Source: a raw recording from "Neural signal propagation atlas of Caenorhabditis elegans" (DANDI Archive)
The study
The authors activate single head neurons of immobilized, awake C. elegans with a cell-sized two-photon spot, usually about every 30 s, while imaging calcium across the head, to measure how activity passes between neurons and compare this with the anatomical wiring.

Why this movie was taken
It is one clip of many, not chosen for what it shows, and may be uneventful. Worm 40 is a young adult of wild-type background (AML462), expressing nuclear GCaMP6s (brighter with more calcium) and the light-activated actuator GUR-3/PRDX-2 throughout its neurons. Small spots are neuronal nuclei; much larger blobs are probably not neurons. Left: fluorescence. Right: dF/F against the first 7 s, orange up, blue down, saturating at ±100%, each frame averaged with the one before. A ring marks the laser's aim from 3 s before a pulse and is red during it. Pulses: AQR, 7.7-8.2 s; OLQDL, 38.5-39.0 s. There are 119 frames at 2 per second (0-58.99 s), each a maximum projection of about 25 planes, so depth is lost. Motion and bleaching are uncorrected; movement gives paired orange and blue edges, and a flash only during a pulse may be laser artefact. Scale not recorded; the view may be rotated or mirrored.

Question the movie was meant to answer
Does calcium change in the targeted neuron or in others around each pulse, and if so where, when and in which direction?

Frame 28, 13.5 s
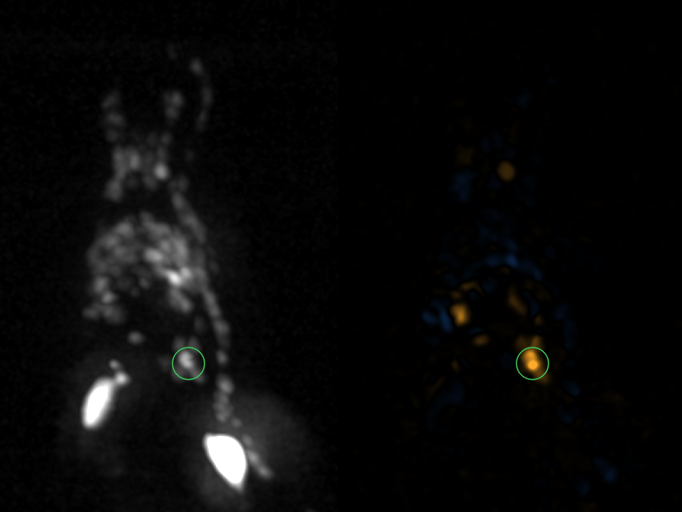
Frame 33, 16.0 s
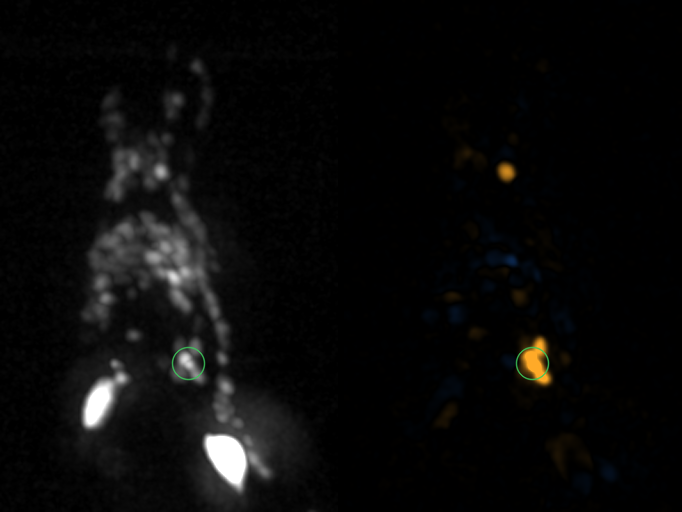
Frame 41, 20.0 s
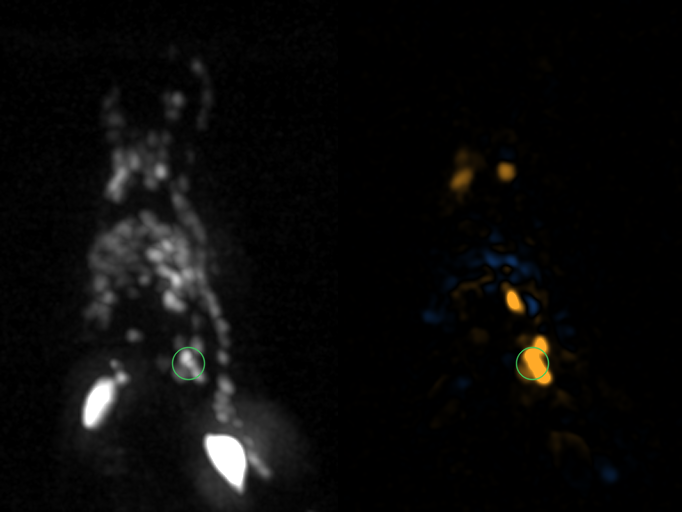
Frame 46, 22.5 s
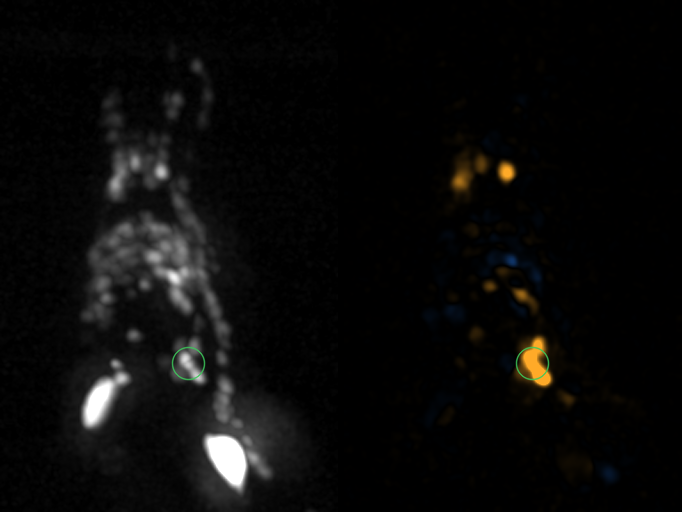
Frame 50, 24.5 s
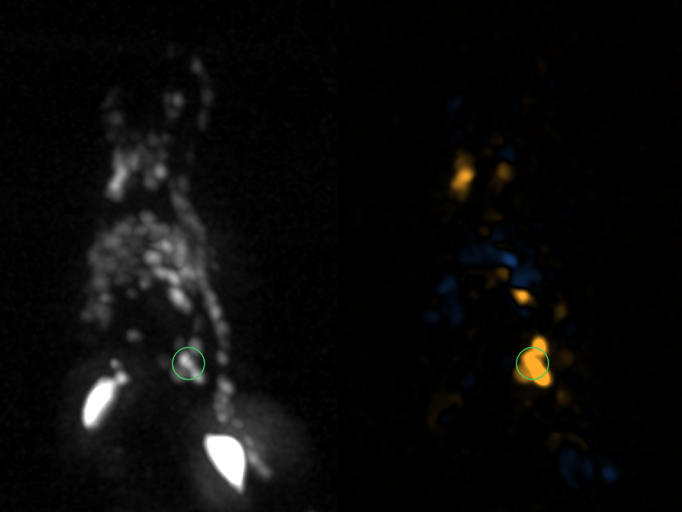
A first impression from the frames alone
A half-second pulse is followed by about 50 s of staggered activity in a small cluster. Seen: AQR rises from about 10 s, after the laser glow has gone. The nucleus just anterior follows by 13-13.5 s and the posterior one from about 14.5-15 s, peaking after AQR. All are still raised at 59 s, with AQR cleared more than its neighbours. Known: GCaMP6s decay takes seconds, so indicator kinetics cannot account for 50 s. Inference: peroxide may persist or spread between adjacent actuator-bearing cells, the neurons may have a long-lived depolarized state, or they may sustain one another through gap junctions or peptides. The growth of neighbours around the target suggests local diffusion as a simple alternative to wiring.

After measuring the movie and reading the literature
Brief laser pulse, long staggered cluster response
In one trial in one worm, a half-second laser pulse aimed at one neuron was followed by that nucleus and four neighbours brightening one after another over seconds and staying above their starting level to the end of the clip 50 seconds later; slow responses are common in other movies of the study, and what links the neighbours is untested.

This is one pulse in one worm, and the tests that would settle its cause (repeated and sham AQR pulses, separated planes, named neighbours, mutants) cannot be run here.

What is seen is solid. The laser glow fills one frame and is gone in the next. The ring-centre nucleus, taken as AQR, then reaches half its rise at 12 s and peaks at 15.5 s. Four neighbours follow with half-rises at 13.5, 15, 16-17 and 22-23 s and peak at 22-27 s. Resampling the noise at three template widths puts the ring-centre nucleus first in 98-99% of runs; the order of the next two is less sure. At the end AQR keeps 7-29% of its peak and the neighbours 29-78%. All five decay meanwhile, so 50 s is time above baseline.

Could processing have made it? Drift is below half a pixel and the display is not saturated. Averaging applies to the right panel, while my traces use the left. Depth projection and smoothing can mix touching nuclei and could shift early onsets, especially the anterior one; they cannot easily make neighbours that peak later and outlast the target. The excerpt hides what happened before 0 s and after 59 s, so a continuing fluctuation or carry-over from an earlier pulse is possible.

Is it unusual? Four of four named targets in the other movies also respond slowly, half-decaying 15-25 s after the pulse. Across 11 pulses the ring position responds in 6, against 71 of 743 far nuclei, so responses do follow the aim. But the ordering does not generalise: in all five other responding pulses some nucleus rose before the target. After the OLQDL pulse in this movie, 4 of 6 near nuclei were scored as rising while the ring position was not. Both weaken a simple chain from target to neighbours.

Diffusing peroxide is poorly supported: delay does not clearly follow distance (n = 5, p 0.28), an equally near nucleus is silent, and 5 of 64 far nuclei join in. Direct excitation of the anterior neighbour is a serious rival, since the glow is brightest on it; the upper-right nucleus received almost none.

I read this as an ordinary slow AQR response with recruitment of others by an unidentified route, at about even odds. AQR is already described as a tonic sensor and a node in predicted peptide signalling. The nearest work is the source paper, which treats target and downstream responses as a class; what remains is the timing in one trial, possibly already inside its averages, whose figures I could not view.

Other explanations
1. Direct off-target excitation of neighbours (about 35% for the anterior nucleus, about 20% for the others). For: the glow's brightest pixel (184,362) lies on the anterior nucleus; near nuclei rise in 4 of 6 after the OLQDL pulse without the ring position. Against: upper right got about 3 counts of glow and rose +380%, lower left got about 14 and rose last and least. The paper says most close neighbours do not respond.
2. Local peroxide diffusion (about 10%). For: the nearest responds first. Against: distance versus half-rise rho 0.6, p 0.28, n = 5, too few to exclude a trend; upper right leads two nearer nuclei; one equally near nucleus is silent; distant nuclei join in; free diffusion over micrometres takes milliseconds (general knowledge). Persistent oxidation inside AQR is not excluded.
3. Coincident spontaneous state change (about 20% for the neighbours). For: widespread rises and falls from 13 s and again near 43 s; nuclei rise before the target in other movies. Against: AQR leads after a flat 7 s baseline.
4. Projection spill, drift, focus or bleaching as the whole effect (under 5%): see checks.
5. Indicator kinetics alone (under 10%): half-decay is 18-25 s after peak; slow nuclear calcium may contribute.

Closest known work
Nearest: PMC10632145 (opened, passages): same dataset, actuator and kind of effect, a stimulated neuron followed by responses in others. Left as new: only this single-trial description of timing and of AQR clearing further than four neighbours; it may be contained in the atlas averages I could not see.
PMC4440410 (opened, passages): AQR, URX and PQR respond tonically to 21% oxygen; a sustained stimulus, not a 0.5 s pulse. It says URX uniquely among the three makes gap junctions with RMG, so an AQR-RMG electrical link should not be assumed.
PMC7615469 (opened, passages): AQR co-expresses peptide ligand-receptor pairs and is high-degree in the long-range peptide network; predicted, not recorded.
PMC9521893 (opened, passages): peroxide sensing by I2 and PHA, with a long-lasting PHA soma response to blue light; no spread between neighbours.
PMC11228852 (TWISP; opened, search terms only): the strain; the passages returned gave no response durations.

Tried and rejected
Measurements against my reading: target-first order fails in 5 of 5 other responding pulses; the ring position does not respond in 5 of 11 pulses; near nuclei rise without the ring position after OLQDL (4 of 6) and in worm 76 (2 of 11 and 1 of 1). Near-versus-far enrichment: 3 of 8 against 5 of 64 here (Fisher p 0.04), but p 0.11 pooled over four movies, so not relied on; that pooled test used 9 listed RMDVR neighbours, where a check counts 13.
Also tried: drift correction; Gaussian unmixing at three widths (order of half-rise kept at all three); glow size as predictor (no simple relation); distance as predictor (not significant). The automatic onsets in a check for the crowded cluster merge neighbours and were not used. The threshold detector can be tripped by motion, especially in the RMDDR movie. One script stopped partway and was completed in a check. Searches for prolonged AQR responses or peroxide spread found no direct report.

